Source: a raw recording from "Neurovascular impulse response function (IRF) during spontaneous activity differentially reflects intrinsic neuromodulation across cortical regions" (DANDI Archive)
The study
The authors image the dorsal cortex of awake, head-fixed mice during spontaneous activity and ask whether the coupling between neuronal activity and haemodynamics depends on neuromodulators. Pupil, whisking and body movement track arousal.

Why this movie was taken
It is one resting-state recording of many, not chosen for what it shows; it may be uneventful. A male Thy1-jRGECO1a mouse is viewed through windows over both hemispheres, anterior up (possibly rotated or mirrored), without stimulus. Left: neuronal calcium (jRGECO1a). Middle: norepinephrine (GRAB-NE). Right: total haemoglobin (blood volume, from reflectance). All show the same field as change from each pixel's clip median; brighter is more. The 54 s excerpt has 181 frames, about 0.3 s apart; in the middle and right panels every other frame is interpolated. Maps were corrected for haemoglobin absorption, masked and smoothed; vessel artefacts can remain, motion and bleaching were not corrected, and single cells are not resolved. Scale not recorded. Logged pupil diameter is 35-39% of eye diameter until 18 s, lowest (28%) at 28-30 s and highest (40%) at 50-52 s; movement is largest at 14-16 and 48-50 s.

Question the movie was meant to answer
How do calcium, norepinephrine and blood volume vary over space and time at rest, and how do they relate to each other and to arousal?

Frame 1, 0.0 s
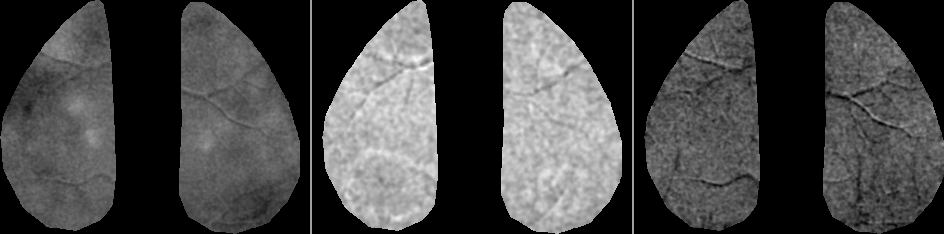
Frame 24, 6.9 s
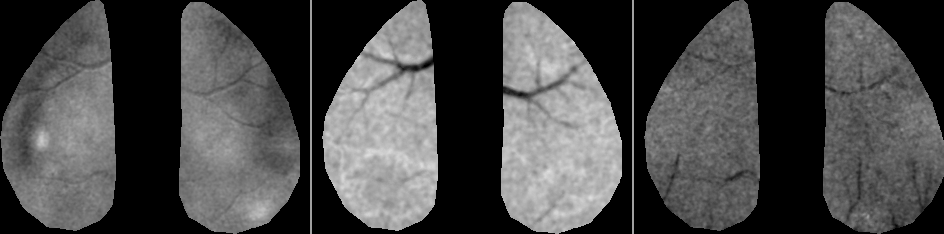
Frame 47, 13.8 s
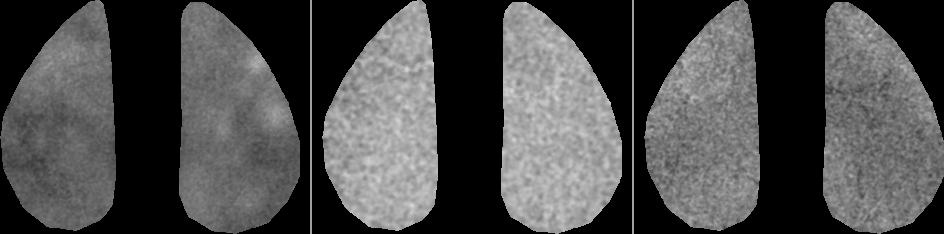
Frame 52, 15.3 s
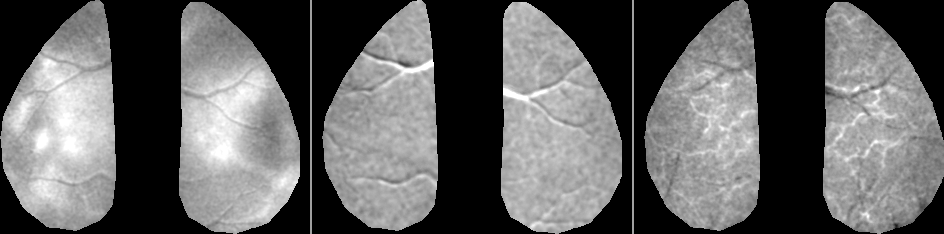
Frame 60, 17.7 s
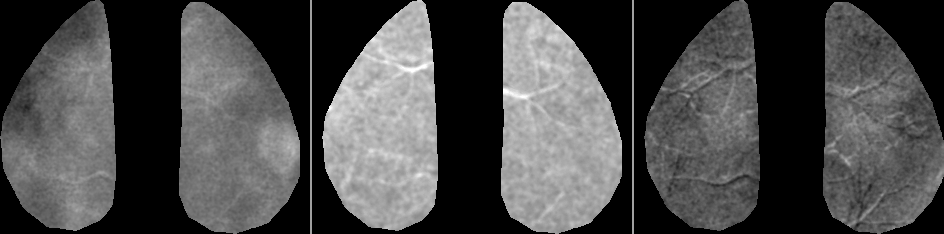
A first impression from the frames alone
One posterior vessel set fills and empties over tens of seconds, roughly opposite to arousal. Seen: the same thin vessels are below their median at 1.5, 4.5, 6.0, 9.0 and 12.3 s. They are above it at 23.1, 24.6, 29.1, 32.4, 36.9 and 38.7 s, then low again at 44.7 and 54.0 s. Their contrast against surrounding tissue reverses even when tissue blood volume is similar, so the field-wide swings do not explain it. Background: the pupil is wide early, narrowest at 28-30 s and widest at 50-52 s. Inference: these vessels (veins or a distinct arteriolar bed) may dilate at low arousal, a vessel-specific slow component hidden in the cortex-wide mean, which did not follow the pupil (-0.06). Slow lateral drift of the brain is the main rival. A thin vessel in hemisphere A goes from low early to high at 50-52 s, which fits drift better.

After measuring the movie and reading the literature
Posterior vessels' blood signal drifts in two patterns
In one resting mouse, thin posterior vessels (probably veins) really do change from low to high blood signal over tens of seconds, but two neighbours rise and fall again while three others only climb, and neither a link to arousal nor a cause is established.

The slow swing did not repeat in the one same-mouse run where it could be tested (0 of 1). Typing the vessels and excluding focus change need data not in the clip. What follows concerns one mouse and one 54 s excerpt.

The first reader saw thin posterior vessels darken, brighten and darken again in the blood-volume map. That is there. V1 is low for 12 s, high from 22 to 39 s and low at the end, with 13 of 13 quoted times correct in sign. Off-vessel lines vary three to ten times less or more on this scale, and flanking tissue explains little except in V6.

"One set" fails. Of seven traced vessels, two (V1, V3) rise and fall, three (V2, V5 and VA in the other hemisphere) become bright and stay so, and two are mixed. V2 lies between V1 and V3.

I first took frame-to-frame flicker as proof that these are separate drainage trees: V1 and V3 flicker together, V2 apparently apart. A lagged test undid this. Shifted by 0.6 s, V2 correlates with V1 and V3 at +0.51 and -0.49, so they share a rhythm out of phase, plausibly aliased breathing, heartbeat or motion. Separateness rests on the slow courses alone, and V1 and V2 still share some of that (0.60).

Straight converging paths, and staying dark while a tortuous network brightened, suggest veins; that is inference. Slow profiles are single peaks, not light-dark edges, which argues against sideways drift as sole cause. But horizontal vessels show slow drift correlated with the climb, and their own slow profiles are also fairly even. VA changes in the GRAB map too. Axial or optical drift is a serious rival for the climbing group.

Arousal is not established. V1 follows the pupil inversely (-0.79), surrogate p=0.13; detrending gives 0.014, uncorrected for eight vessels. V2 and VA do not follow it.

Processing matters: each pixel's clip median is subtracted, so a monotonic drift necessarily appears as dark then bright. One haemoglobin frame in six is kept, so fast rhythms alias. The excerpt is 54 s of a 600 s recording and holds one pupil swing. Two-wavelength haemoglobin can misread thick vessels.

Haemoglobin loss in draining and meningeal veins at locomotion is known (PMC11931294), as are diverse dural responses (PMC4181491). The source paper was not found. What is left is neighbouring vessels with different slow courses at rest, cause untested.

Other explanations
1) Lateral drift alone: about 0.1 for V1/V3. Against: even profiles and different courses in nearly parallel V1 and V2. For: slow edge signals of two horizontal vessels correlate 0.56-0.86 with most vessels (LeftPostHoriz with V2 0.86, VA 0.85; trunk with V1 0.70), a check, so some drift is present.
2) Axial/focus/tilt drift or glare: about 0.45 for V2/V5/VA, about 0.2 for V1/V3. For: three vessels in two hemispheres climb together (slow r 0.95-0.99); VA and the trunk also change in GRAB (slow r with haemoglobin -0.95, -0.83). Against for V1-V3: their GRAB slow SD (0.02-0.05%) is no larger than off-vessel (0.04-0.05%); not decisive because GRAB was corrected using these haemoglobin maps. Nor is this clean: V1 and V2 GRAB still correlate 0.76 and 0.94 with haemoglobin, at that tiny amplitude.
3) Oxygenation or path-length error leaking into two-wavelength total haemoglobin: about 0.2, untestable without HbO/HbR.
4) Fast flicker is aliased breathing, heartbeat or motion: about 0.7 for the FAST part. Haemoglobin is kept once per 0.6 s; lag-1.2 s autocorrelation is -0.55 (V1), -0.39 (V2), -0.45 (V3), and -0.35 in the moving trunk, -0.64/-0.73 in the other run. It does not by itself explain the slow reversal.
5) Noise or display scaling: rejected by off-vessel lines.

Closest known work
Nearest opened: PMC11931294 (passages). Total haemoglobin in large draining and meningeal veins falls early at locomotion onset in awake mice. Same: vein-specific haemoglobin changes distinct from tissue, lower with behavioural activation. Differs: locomotion-triggered averages over seconds, many sessions, midline and meningeal veins; here one unaveraged swing over tens of seconds at rest.
PMC4181491 (opened): most dural vessels constrict in locomotion, a few do not respond or dilate, pial veins dilate slowly. Same: surface vessels differ individually. Differs: two-photon diameter, running.
PMC7758068 (passages; abstract): blood volume and arteriole diameter rise in sleep. Same direction with low arousal; differs: arterioles and field, sleep.
Left as new: only that neighbouring posterior vessels in one resting excerpt follow different slow courses. Gao & Drew 2016 and Huo et al. 2015 were seen only as references.

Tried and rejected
Independent trees from fast flicker: claimed from zero-lag maps, withdrawn after the lagged test. Pupil as common driver: only V1 detrended passes, uncorrected; null in the same mouse's other run. Movement: |r|<=0.24 in the main run; one Y arm in the other run -0.33, p=0.048, uncorrected. Lateral shift as sole cause: even profiles. Norepinephrine: whole-field GRAB vs V1 -0.69, p=0.08, others weaker. Local GRAB contrast is inconsistent in sign. The single-pixel seed in the other run landed on an artery-like network and was replaced by traced vessels. The automated screen mixes vessel types and is not evidence for arousal.

